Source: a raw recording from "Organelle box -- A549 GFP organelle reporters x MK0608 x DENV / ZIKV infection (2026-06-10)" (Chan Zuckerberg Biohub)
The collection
Live human lung adenocarcinoma A549 cells carry one GFP organelle marker and one mCherry virus reporter. Wells are uninfected or infected with dengue or Zika virus, with MK-0608 (blocks viral genome replication) or its solvent DMSO.

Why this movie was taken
It is one of 11 fields of the dengue plus DMSO condition (well C3) with this marker; fields may overlap and are not independent replicates. Top left: GFP-G3BP1, a stress granule marker. Top right: label-free phase, one plane. Bottom left: mCherry pAL40, a dengue infection sensor. From general knowledge, such sensors are anchored in the endoplasmic reticulum and move into the nucleus once cut by the viral protease. Bottom right: merge, GFP green, mCherry magenta. Spinning-disk confocal, 4 frames at 0, 6, 12 and 18 h after the first; filming began a few hours after virus was added, dose not given. 0.352 µm per pixel. GFP is a maximum projection that may not span the whole cell depth; gamma 0.7, bright parts can saturate; bleaching, drift and focus are uncorrected. Cells can move, divide or detach unseen between frames.

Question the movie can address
In dengue-infected cells without the drug, do the distributions of the sensor and of G3BP1 change over 18 h, and how do they compare from cell to cell?

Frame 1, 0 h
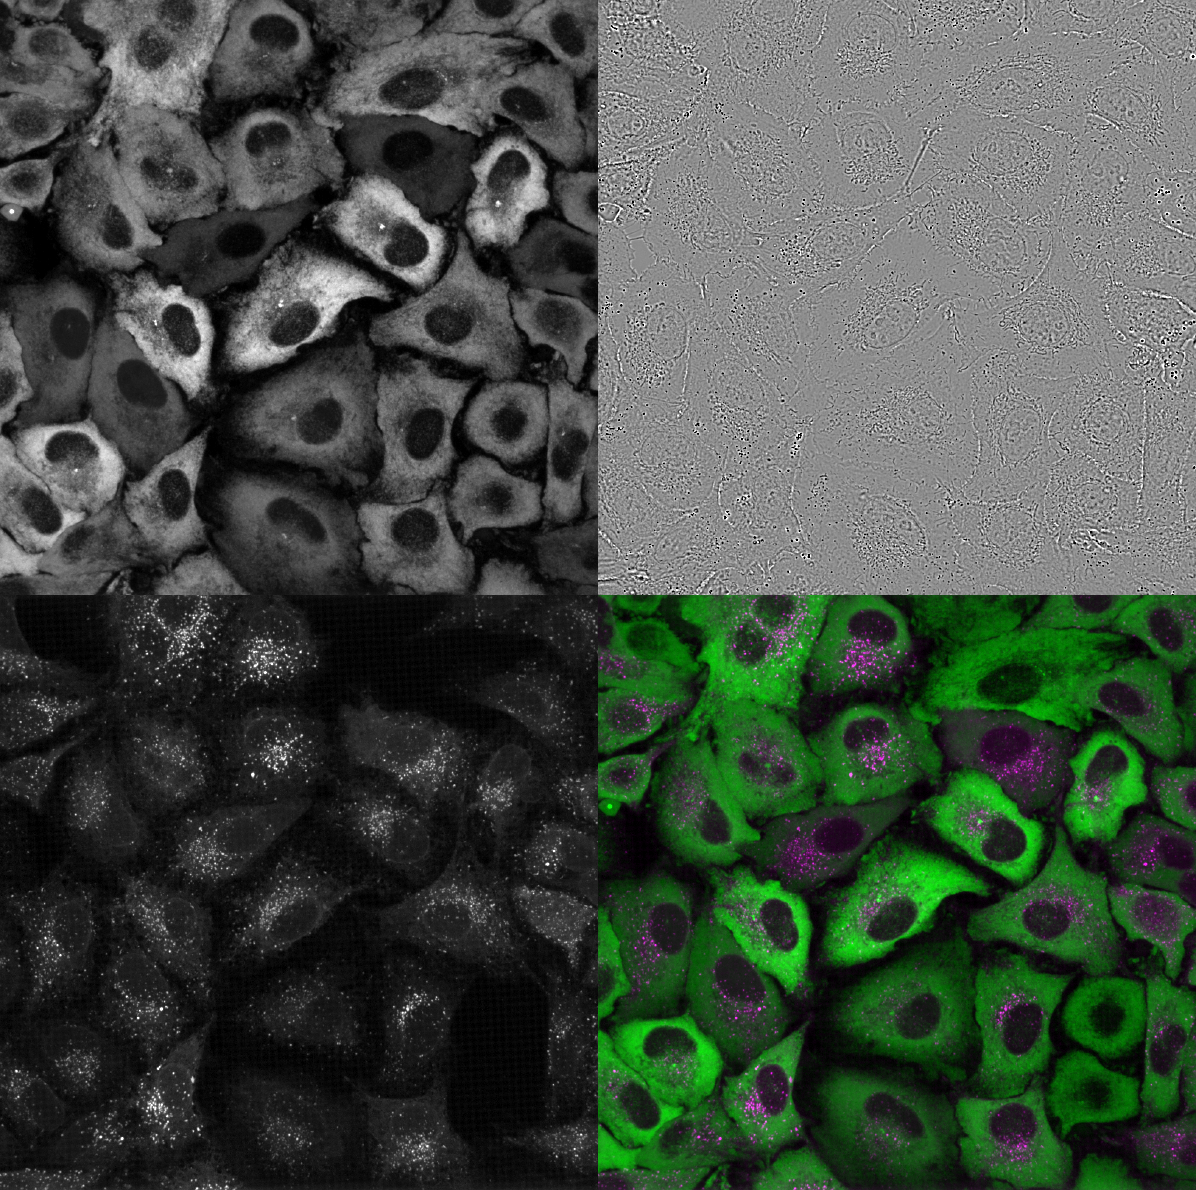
These A549 cells report two things at once: where the stress granule scaffold G3BP1 sits, and whether dengue protease is active. G3BP1 is an RNA-binding protein, normally dispersed in the cytosol, that condenses with stalled mRNAs into granules when translation initiation is blocked. Dengue translates its genome at the ER into a polyprotein, which its NS2B-NS3 protease helps cut; cleavage of an ER-anchored sensor should free mCherry to enter the nucleus. Without the drug, replication can proceed, so the movie asks which cells convert the sensor and whether G3BP1 condenses in them.

At this point the cells look unstressed and mostly before detectable protease activity. They are spread and nearly confluent, with G3BP1 smooth through the cytoplasm and low in nuclei, at levels that differ severalfold between neighbours, probably from unequal transgene expression. Several cells hold one or a few bright G3BP1 spots near the nucleus, too few to suggest a full stress granule response. The sensor lies in a faint cytoplasmic haze and in perinuclear puncta, possibly lysosomes retaining acid-resistant mCherry, while nuclei show no clear accumulation. A few cells, including two rounded neighbours, have almost no sensor, so their infection cannot be read.

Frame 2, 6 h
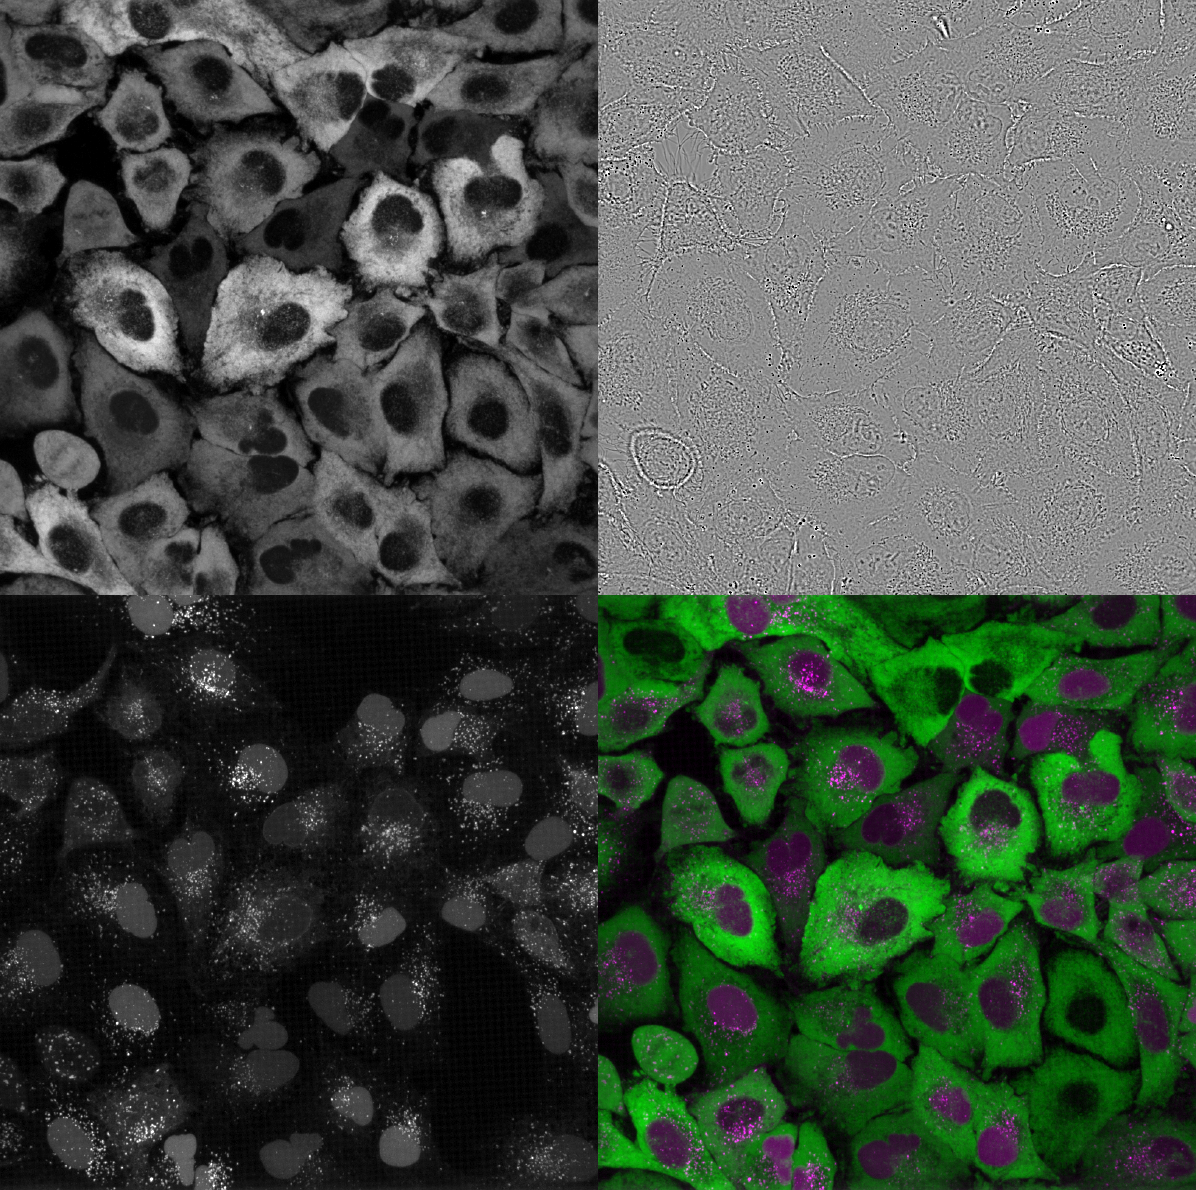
Dengue protease has probably become active in most readable cells within these six hours. The sensor now fills their nuclei evenly, while its cytoplasmic haze has thinned, as expected if cleavage frees mCherry from the ER; nuclei of uninfected cells of this line stay no brighter than their surroundings. Conversion is uneven: roughly a third of readable interphase cells, several of them small, still hold the sensor in the cytoplasm. Two strongly G3BP1-expressing cells show it most clearly, with dark nuclei outlined by a faint sensor rim, consistent with uncut sensor in the nuclear envelope. These cells are either uninfected or lagging. Perinuclear puncta persist in converted cells, which fits mCherry held in lysosomes beyond the protease's reach. Sensor-poor cells remain unreadable.

G3BP1 stays dispersed, with only occasional spots, even where the sensor has converted. Protease activity therefore has not brought a visible stress granule response. In other work dengue represses host translation, including in A549 cells, and in Huh7 cells it does so without granules (PMC5225315), so dispersed G3BP1 does not prove that translation is intact. Several converted nuclei are indented or lobed, but such nuclei are as common in uninfected cells of this line, so they cannot be read as a mark of infection. Two cells whose G3BP1 fills them except for a central band are probably in metaphase, so division continues; with the nuclear envelope open, their sensor cannot be scored.

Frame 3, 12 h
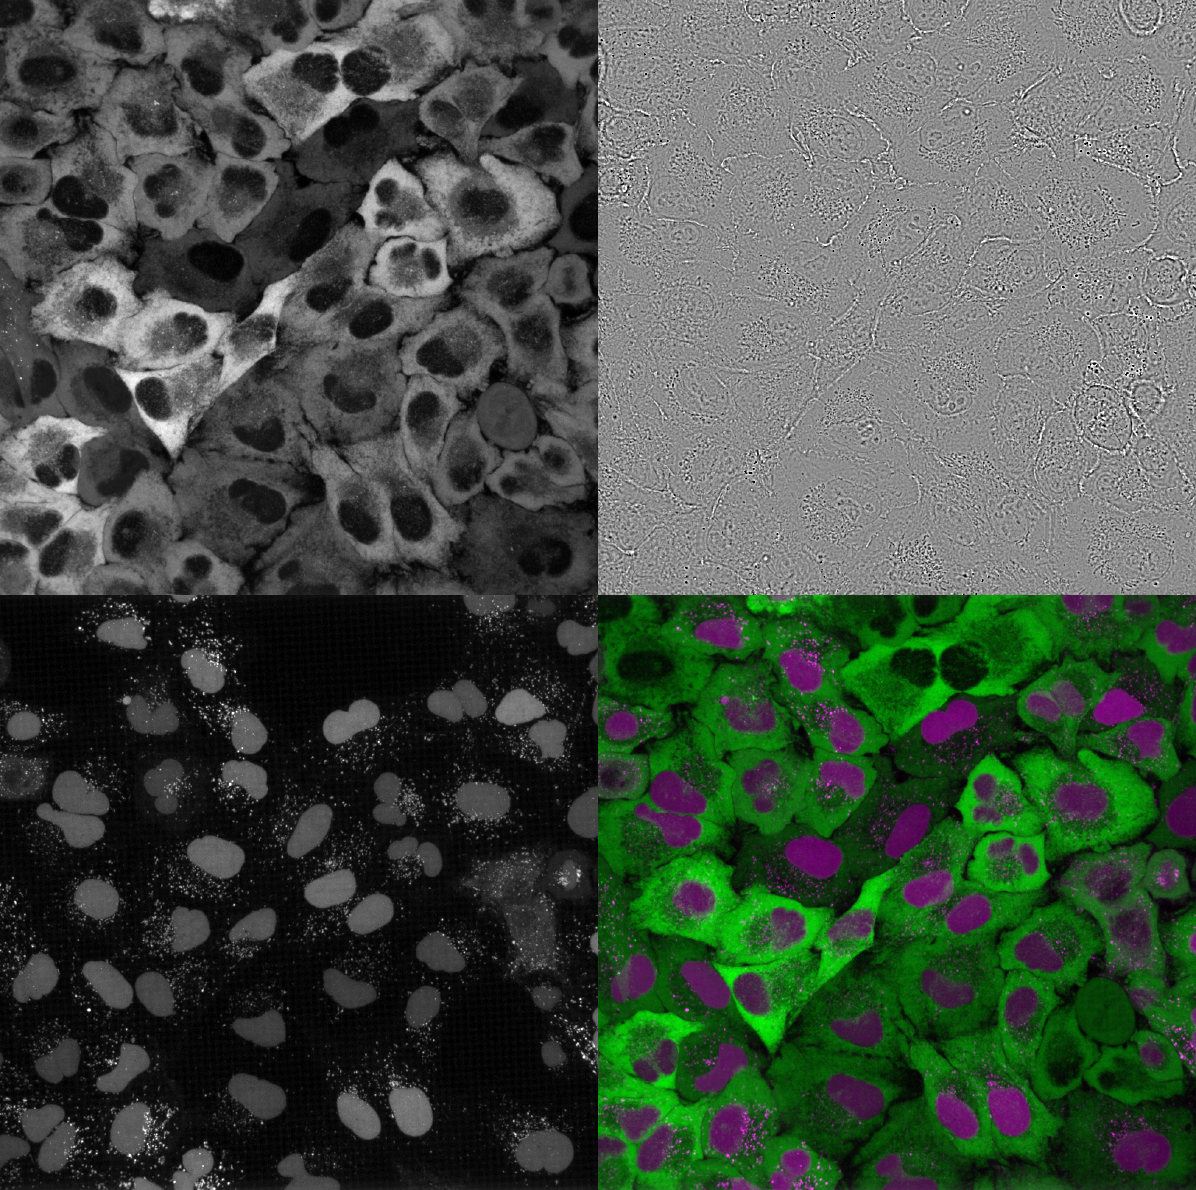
Dengue protease activity has spread to nearly every readable cell. Sensor mCherry fills most nuclei and little cytoplasmic haze remains, so the uncut ER pool is probably nearly used up. The strongly G3BP1-expressing cells that had dark nuclei appear to have been lagging rather than uninfected: cells of similar brightness in the same neighbourhood, including a small pair that may be daughters, now have nuclear sensor. A few cells, notably two neighbours, still hold hazy cytoplasmic sensor with little nuclear enrichment. They may be infected later or uninfected. The field holds more cells than at 6 h and some are rounded, so division has probably gone on during infection.

In many converted cells G3BP1 is dimmer and grainy beside the nucleus, which often curves around this zone. Uninfected cells of this line have the same zones and the same lobed or multiple nuclei, so both are probably ordinary A549 anatomy, with Golgi, centrosome and lysosomes crowding out cytosol. Viral membranes may be enlarging the zone, but nothing here separates them from it.

G3BP1 remains dispersed in most cells despite hours of protease activity. One weakly expressing cell has scattered small spots, not clearly stress granules. Either translation is not blocked in a way that triggers granules, or the virus suppresses their assembly, as it does in other cells.

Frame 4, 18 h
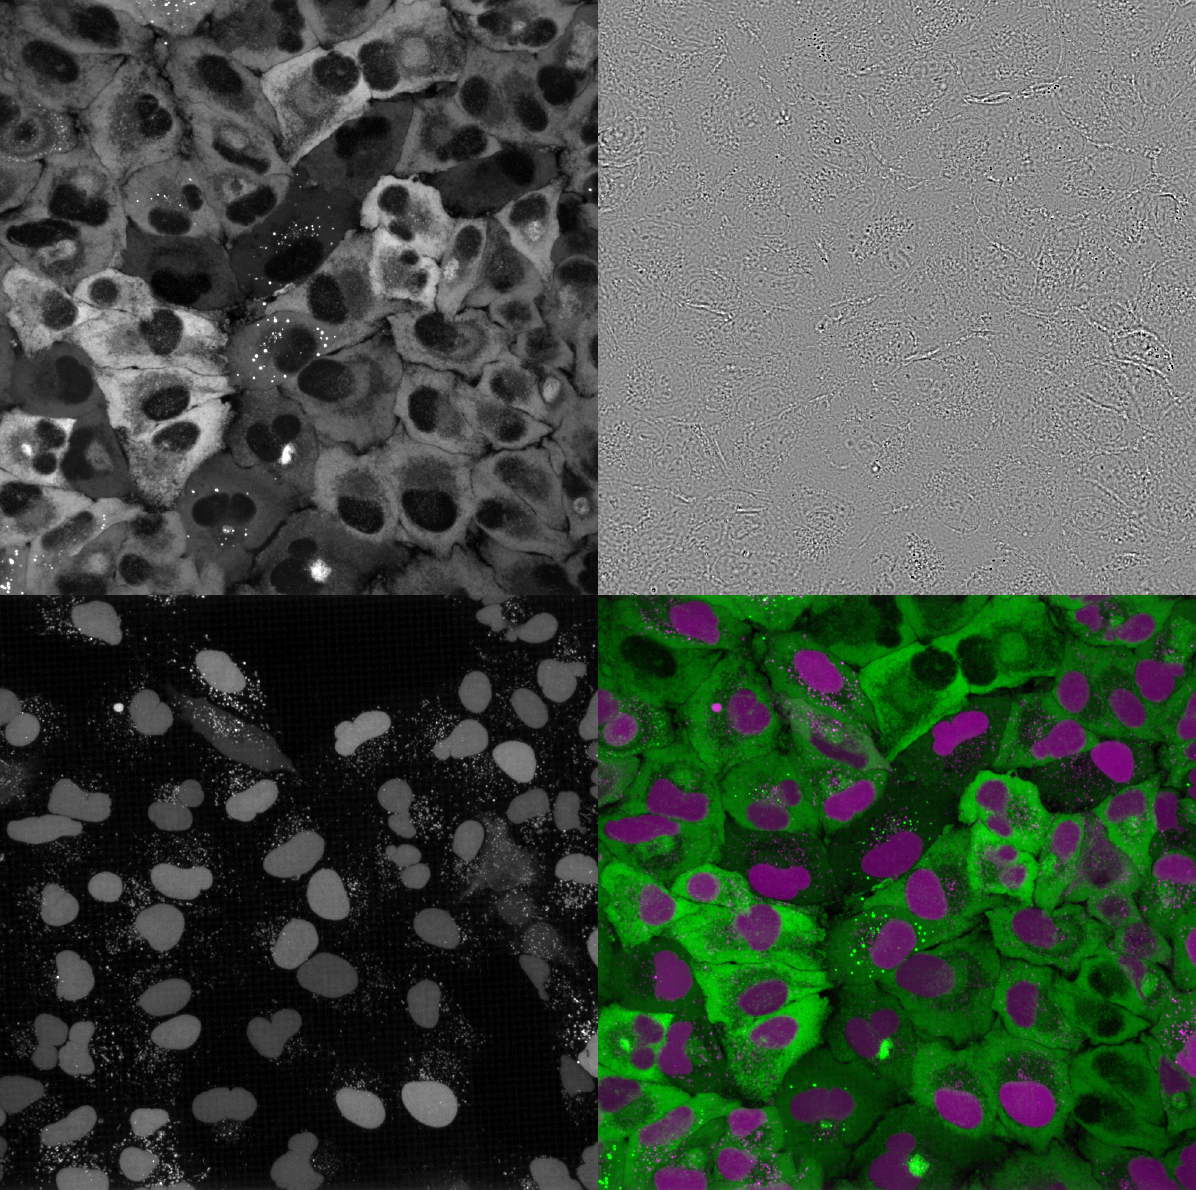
G3BP1 has now condensed in a minority of cells, several hours after most had converted the sensor. Some carry scattered, round, bright cytoplasmic foci. A few others hold one compact, irregular G3BP1 mass beside a lobed or double nucleus. The clearest examples have sensor-filled nuclei, and the foci lack mCherry, so they are not the sensor's puncta. Several express G3BP1 weakly, so overexpression alone is a poor explanation.

Accumulating viral double-stranded RNA may have activated PKR, stalling translation and seeding stress granules. RNase L-dependent bodies are at least as likely: in A549 cells given synthetic double-stranded RNA, RNase L activity blocks canonical granules and yields small G3BP1 foci instead (PMC7008361). The compact masses may be aggregated protein or G3BP1 gathered near viral membranes.

Most converted cells still keep G3BP1 dispersed, so any suppression is incomplete rather than absent. The dim perinuclear zone now encloses a brighter G3BP1 patch or ring in a dozen or so cells, one of them sensor-poor. Uninfected fields show such patches only rarely and faintly, so they could be G3BP1 at a viral compartment.

One cell appears to have lost nuclear confinement of its sensor: a nucleus filled at 12 h is now no brighter than the cytoplasm around it, though G3BP1 still marks the nucleus. A leaky envelope is possible, since dengue protease cleaves nucleoporins in Huh7 cells (PMC7354628); mixing during a division is another. A few other cells keep hazy cytoplasmic sensor, suggesting late or absent infection.

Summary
Dengue translates its genome at the ER, and its NS2B-NS3 protease helps cut the resulting polyprotein. In these A549 cells it should also cut an ER-anchored sensor, freeing mCherry to enter the nucleus. G3BP1 separately reports condensation of stalled mRNA-protein complexes. At 0 h the sensor was cytoplasmic haze and puncta, nuclei lacked it, and G3BP1 was dispersed apart from occasional spots. By 6 h sensor filled about two thirds of readable nuclei; the rest lagged. By 12 h nearly all readable cells had converted and the haze was largely gone, while G3BP1 still stayed dispersed in most, so protease activity probably came first. By 18 h a minority of cells held scattered G3BP1 foci or one compact mass, and others a brighter patch beside the nucleus. This late response may reflect antiviral RNA sensing, such as PKR or RNase L activation, that most cells avoid or suppress; the movie does not test that. Division continued and the cell layer stayed dense, without widespread loss.

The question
Largely answered for the sensor, partly for G3BP1. Sensor is nuclear in 0 of 25 measured readable cells at 0 h, 16 of 23 at 6 h, 24 of 26 at 12 h and 28 of 30 at 18 h. In two uninfected fields at most about one cell in ten passes the same threshold at any time. In two MK-0608 fields conversion is delayed, with 2 of 52 and 3 of 43 cells at 6 h but 32 of 53 and 43 of 50 at 18 h, so conversion depends on infection and is slowed, not abolished, by the drug. G3BP1 changes later and in fewer cells. Clustered foci rise about fourfold by 18 h here, and more in another field of this well, where some cells already have foci at 12 h. Uninfected fields show no rise, and the drug fields only a few such cells. Condensation therefore goes with dengue infection, but most converted cells lack it, so sensor cleavage alone does not predict it. Six-hour gaps prevent timing the delay in individual cells, sensor-poor cells cannot be read, and fields of one well are not independent replicates.

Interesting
1. G3BP1 condenses in two forms at 18 h: scattered round foci and single irregular masses beside lobed or double nuclei. They could be stress granules or RNase L-dependent bodies, and aggregates, respectively. The difference in form is clear, the identities are not. Test with eIF3 and poly(A) RNA staining, cycloheximide, and PKR or RNase L knockouts.

2. Brighter G3BP1 patches appear inside the dim perinuclear zone at 18 h. The dim zones and the lobed or multiple nuclei are not signs of infection, because uninfected cells have them too, but the patches are rare and faint there. In other work dengue gathers its replication membranes beside the nucleus (PMC10754076), so the patches may mark that compartment. Confidence is moderate for the patches, low for their identity; one lies in a sensor-poor cell. Test with NS3, double-stranded RNA and Golgi staining, plus electron microscopy.

3. One cell appears to go from nuclear sensor at 12 h to sensor spread evenly through nucleus and cytoplasm at 18 h. Dengue protease cleaves nucleoporins in Huh7 cells (PMC7354628), so its nuclear barrier may have failed, although division or a dying cell could do the same. It is a single cell matched by its neighbours. Test with frames every few minutes, a nuclear envelope marker and a second nuclear-import reporter.

